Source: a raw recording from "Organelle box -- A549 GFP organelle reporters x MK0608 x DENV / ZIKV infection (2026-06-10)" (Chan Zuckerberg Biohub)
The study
Live A549 human lung adenocarcinoma cells carry one GFP organelle marker and one mCherry virus reporter. Wells are uninfected or infected with dengue or Zika virus, with MK-0608 (an inhibitor of viral genome replication) or DMSO vehicle.

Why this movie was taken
It is one of 9 fields of well 04, the uninfected arm with 30 uM MK-0608; fields of a well may overlap and are not independent replicates. It serves as a drug-only control beside uninfected DMSO and Zika-infected wells. Top left: GFP-TOMM20 (mitochondrial outer membrane), maximum projection that may miss part of the cell depth. Top right: label-free phase, one plane. Bottom left: mCherry pAL17, a Zika translocation sensor; from general knowledge, not the record, such sensors are anchored in the endoplasmic reticulum and move into the nucleus when cut by viral protease. Bottom right: merge, GFP green, mCherry magenta. Spinning-disk confocal, 0.352 µm per pixel, 4 frames at 0, 6, 12 and 18 h after the first frame. Contrast is fixed, gamma 0.7; bright parts may saturate. Bleaching, drift and focus are uncorrected, and cells may move, divide or detach unseen between frames.

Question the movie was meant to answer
In uninfected cells given MK-0608, do mitochondrial shape and distribution, sensor location and brightness, or cell number and appearance change over 18 h?

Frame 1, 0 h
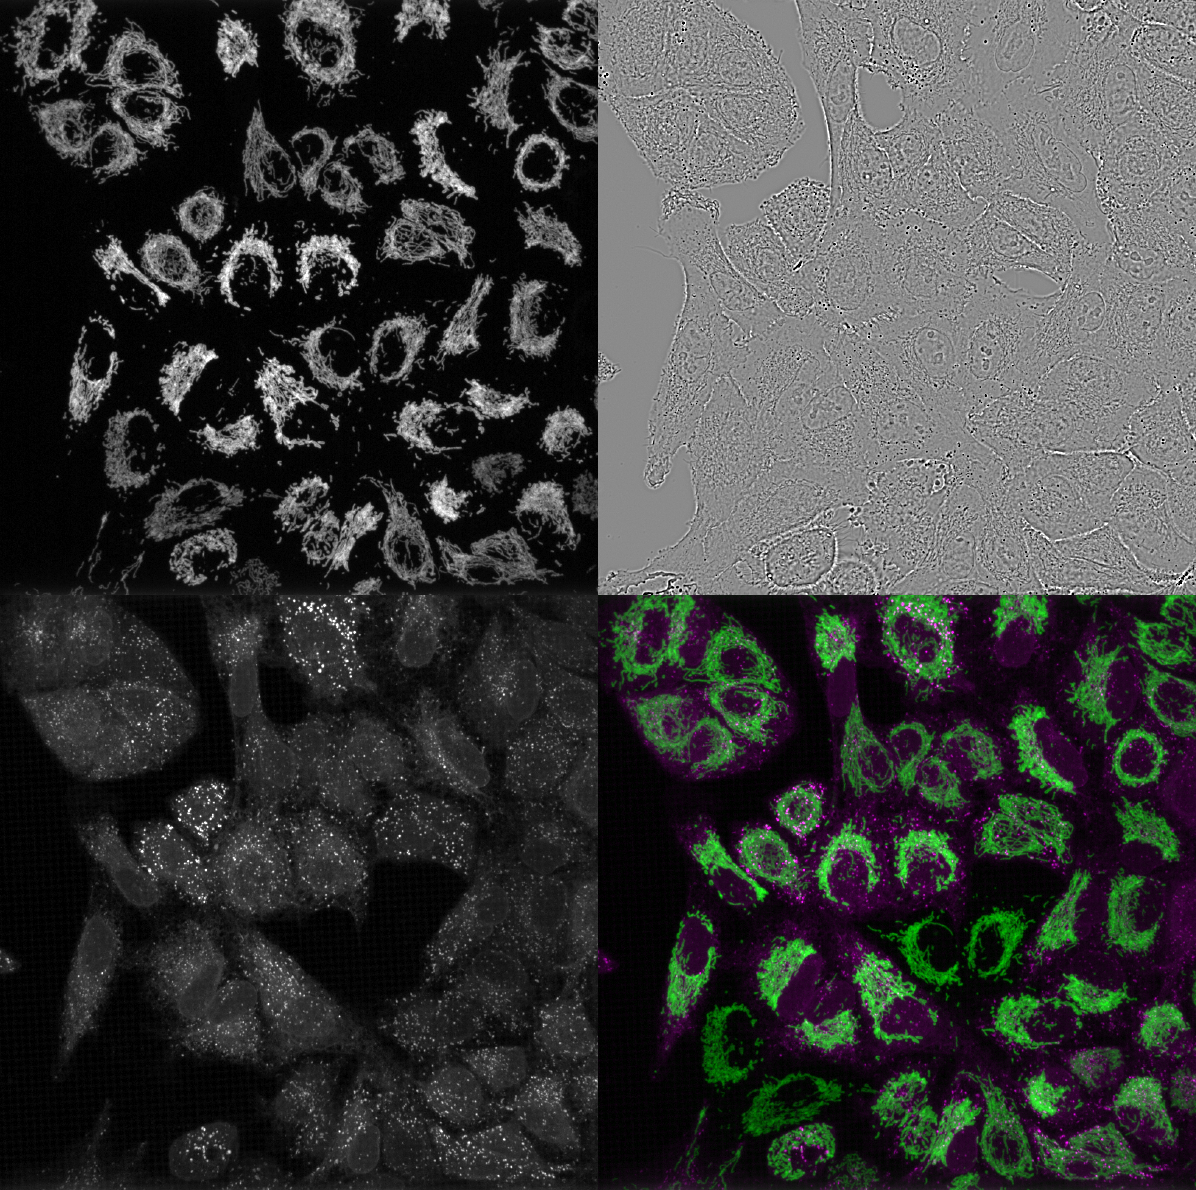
These A549 lung epithelial cells form a nearly confluent sheet, with flat nuclei and nucleoli visible in phase and a few gaps and free edges. GFP-TOMM20, part of the import machinery of the mitochondrial outer membrane, outlines mitochondria, whose shape reflects the balance of fusion, fission and transport along microtubules. MK-0608 (7-deaza-2'-C-methyladenosine) is a nucleoside analogue that, once phosphorylated, blocks viral RNA polymerase; it inhibits Zika virus in culture (PMC4862633). With no virus here, the experiment probes the drug's effect on the host; related 2'-C-methyl nucleotides are used by, and inhibit, mitochondrial RNA polymerase in vitro (PMC3499576), so mitochondria are a sensible place to look for toxicity.

At the start, most cells hold dense tubular networks around the nucleus, as rings or as caps on one side. Some carry shorter, separate pieces, and long filaments extend in others, so fusion and fission already differ between cells.

The sensor gives diffuse signal plus puncta, which are large and bright in a few cells; these may be mCherry surviving in lysosomes. Two mitochondria-labelled cells in the centre and two more toward the lower left have almost no sensor, so expression is uneven. Some nuclei show signal equal to or above their cytoplasm without any viral protease, so this is the background against which translocation must be judged. Two compact, bright-bordered cells touch at the lower edge, perhaps recent daughters; elsewhere the cells are flat and attached.

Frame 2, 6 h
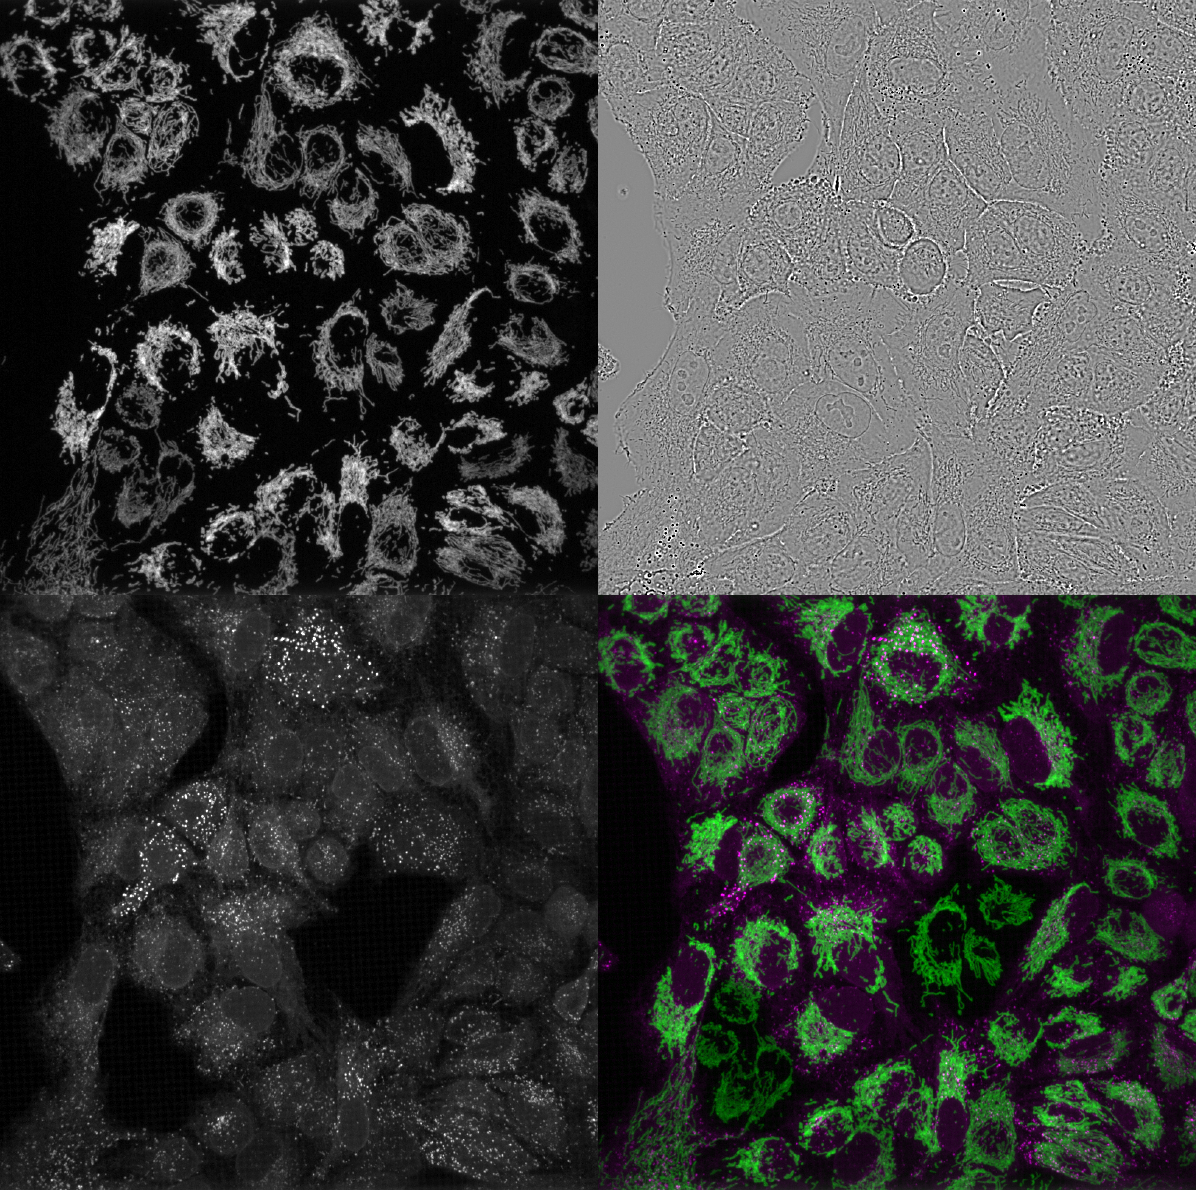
The sheet is still growing and closing its gaps under MK-0608, so the drug has neither arrested these cells nor visibly killed them. Bare area has fallen from about 6% to 3% of the field. Where two cells wore mitochondrial caps, there are now four smaller clusters, and two of these lie in compact, bright-bordered cells that touch each other in phase. Two unseen divisions are the likeliest source. The mitochondria of the compact cells are short pieces spread around small nuclei. In other cells, CDK1/cyclin B1 activates Drp1 to fragment mitochondria for mitosis, while cells held at G1/S have interconnected networks (PMC3542011), so this looks more like cell cycle than toxicity, especially as neighbours keep long networks.

In the sensor-poor central patch, two networks have become three, the two small ones in compact cells with bright borders; all remain sensor-poor, as expected if daughters inherit low expression. The sensor-poor pair at lower left has likewise become three, again with two small neighbouring networks. The upper-left island also holds more, smaller networks and has spread, and gaps beside it have narrowed or closed.

A large cell from the lower-left edge, which had shown only thin mitochondria-bearing tips, has advanced into the left gap. Its mitochondria form a fan of long, nearly parallel filaments, probably along microtubules, and its body carries phase-dense granules.

Sensor puncta stay large and bright in both cells of the left-centre pair; the lower cell also carries them into a protrusion. No general shift into nuclei is evident.

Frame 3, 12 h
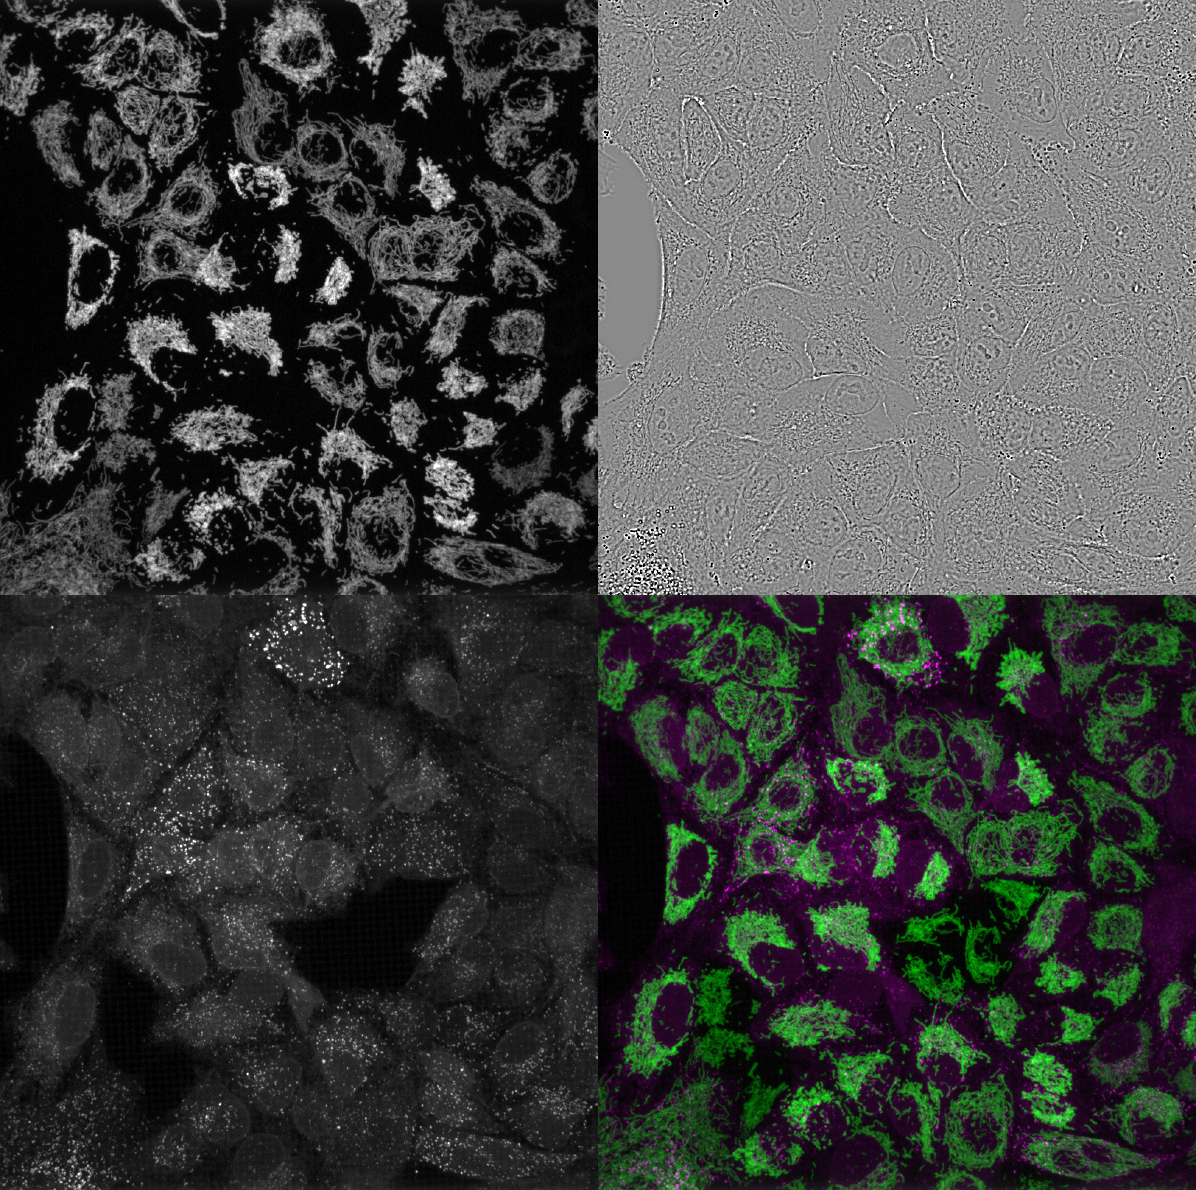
The sheet is still proliferating and closing under MK-0608: the notch beside the upper-left island has filled, and the remaining left gap has a smooth, concave edge, possibly under actin tension. The bright-bordered compact pair seen at 6 h is gone from phase, and four strongly labelled mitochondrial clusters remain nearby; three are dense caps beside flat nuclei, while a fourth, a patchy ring, lies higher and may be a daughter that moved. That recovery supports recent division over drug-induced fragmentation. In the sensor-poor central patch, three networks have become four, probably through another unseen division. More divisions are likely in the island, where a new compact, bright-bordered cell holds a small network, and at lower right, where two bright clusters of short mitochondria replace a single ring.

Mitochondria in several central cells look more compact, with shorter extensions, while neighbours keep long filaments. Uninfected DMSO fields show similarly compact clusters at this time, so the change does not point to the drug; crowding is a plausible cause.

The large granular cell at lower left has moved further in and now looks thick, with hazier, overlapping mitochondria. Its granules were already present at 6 h, so this is mainly its body entering the field, though more granules may also have formed. What they are is unknown; DMSO wells also contain cells with many phase-dense granules.

The left-centre pair keeps puncta of much the same size, now dimmer at their brightest and intermingled where the cells meet. The top cell retains large puncta. Nuclei show no general sensor gain.

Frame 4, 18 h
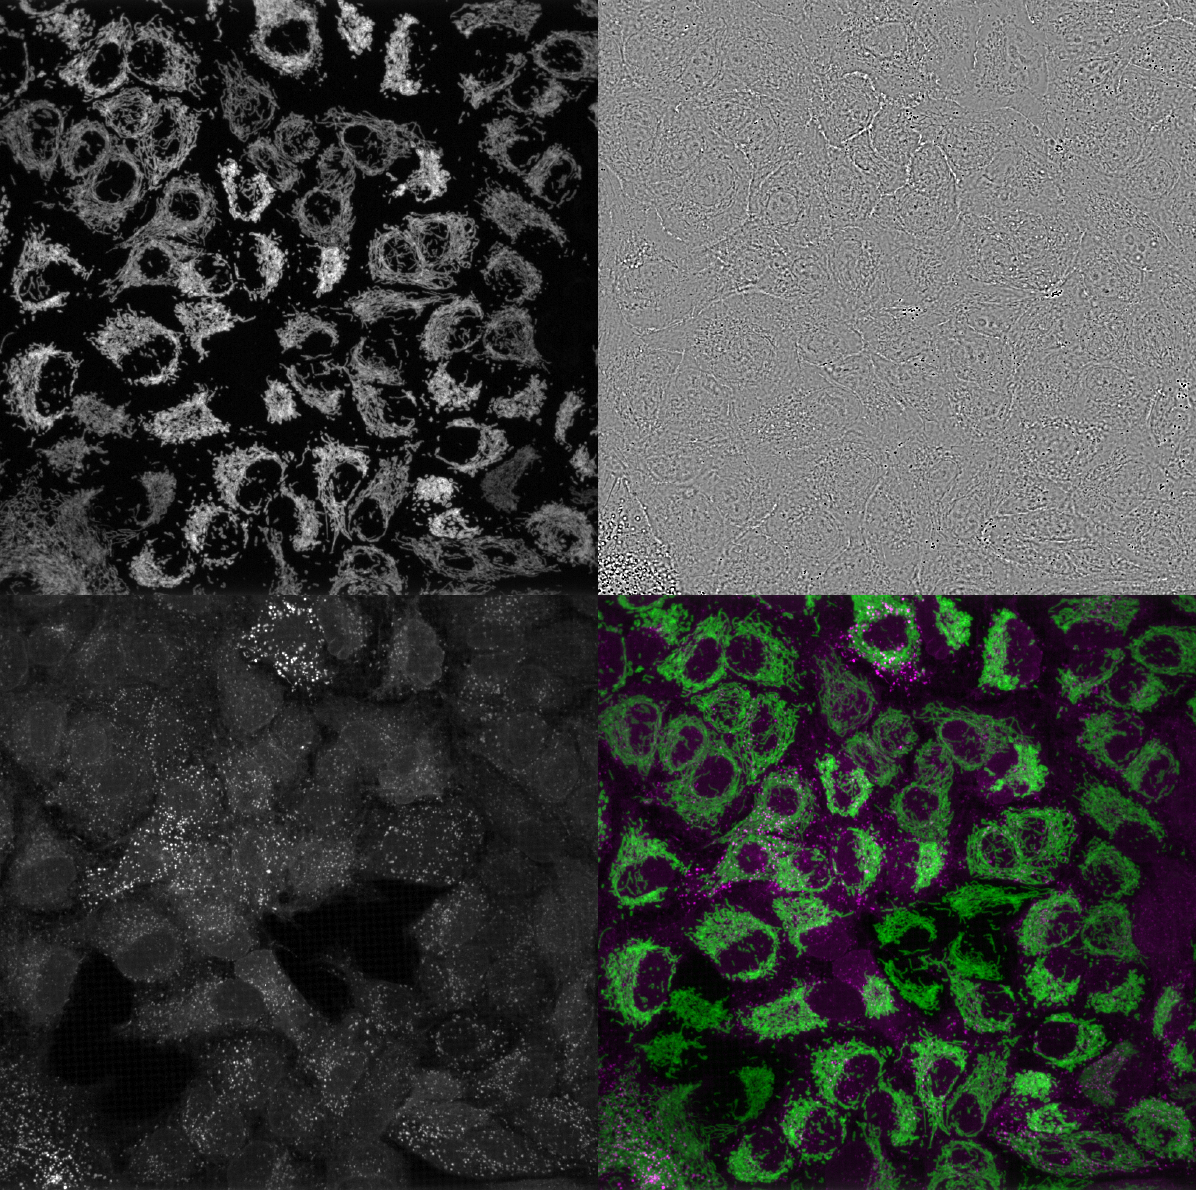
The sheet has now sealed the left gap, so cells under MK-0608 can still spread and migrate after 18 h; phase shows continuous cytoplasm where the curved free edge was. In the upper centre, two small networks now sit side by side within bright cell borders where a larger ring lay, probably the products of another unseen division.

Several cells whose mitochondria looked compact at 12 h have reopened them into broad caps and rings around the nucleus. This weakens the idea of progressive crowding or drug-driven collapse and suggests reversible rearrangement as cells reshape. The small pair at lower right remains compact and fragmented. It appeared at 12 h in place of a single ring, so these are probably daughters that have not yet respread, but local stress is not excluded there.

The large granular cell at lower left stays attached and keeps filamentous mitochondria, arguing against overt death. Sensor-poor patches persist where phase shows cells, the central one still with four networks and the lower-left one with three; the top cell keeps its large puncta. No general nuclear shift appears. Uninfected DMSO fields show the same mixture of rings, caps and compact clusters, so no gross drug effect on mitochondrial shape stands out; subtle ones remain unresolved.

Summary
This A549 sheet stayed alive, motile and apparently proliferative under MK-0608. Its cells shape their mitochondria through fusion, fission and transport, and GFP-TOMM20 displays the result. At 0 h most cells held perinuclear networks, and open space bordered the sheet. By 6 h two cells with capped networks had been replaced by four smaller clusters, two of them short, scattered mitochondria in compact, touching cells, probably from unseen divisions. By 12 h these had mostly regathered beside flattened nuclei. Other central cells looked compact at 12 h, and several had broader caps or rings by 18 h, so the changes seem largely reversible. A large granular cell crawled in from the lower left from 6 h. The sheet filled its upper notch by 12 h and sealed its left gap by 18 h, bare area falling from about 6% of the field to none. The sensor stayed diffuse and punctate, with no general nuclear gain; no viral protease is expected here. Six-hour intervals leave the divisions and the identities of many cells inferred.

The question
The movie answers this largely for gross effects. Mitochondria rearranged in individual cells, but the sheet showed no progressive fragmentation or collapse by 18 h, and two uninfected DMSO fields show the same caps, rings, compact clusters and, in one, compact touching pairs with short mitochondria. A fragmented pair at lower right, probably daughters born between 6 and 12 h, had not respread by 18 h. Mean GFP-TOMM20 brightness within mitochondria fell about 15% here and in another field of this well but hardly changed in the two DMSO fields; incoming dim cells, density or well differences could explain this, so it is only a lead. The sensor showed no general relocation. Some nuclei matched or exceeded their cytoplasm from 0 h, as in DMSO, setting the false-positive background; in a DMSO-treated Zika field, by contrast, many nuclei became plainly brighter by 12 to 18 h. Diffuse sensor level over covered areas held within about 5%, while the brightest puncta dimmed in drug and DMSO fields alike. Cell number rose from roughly 50 to 70 by eye, through probable division and perhaps immigration, without widespread rounding or detachment; a rough automated index rose in DMSO too. With one well per arm, subtle drug effects remain unresolved.

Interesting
1. Sensor-poor cells form lasting patches while keeping GFP-TOMM20. The central patch went from two networks to four between 0 and 12 h, and one at lower left from two to three by 6 h, suggesting heritable silencing or loss of the sensor. DMSO fields have such patches too, so the drug is not needed. I am fairly confident of the patches, less of the mechanism. Lineage tracking, sorting and transgene PCR would test it; such cells cannot report infection.

2. The top cell and the left-centre pair keep large sensor puncta for much of the movie, whereas most neighbours have small ones. In the pair the brightest puncta dim after 6 h while their size changes little until late. Lysosomes may store mCherry, which is known to stay fluorescent there (PMC3931630), and bleaching may contribute to the dimming. The contrast between cells is clear, but lysosomal identity is a guess. LysoTracker or LAMP1 with faster imaging would test it.

3. Two mitochondrial rings right of centre stay side by side for 18 h in a region of shared sensor texture. A straight phase-bright boundary runs between them at 0 and 6 h, which favours two adherent cells, perhaps sisters, over one binucleate cell. My confidence is moderate; membrane and DNA labels would decide.

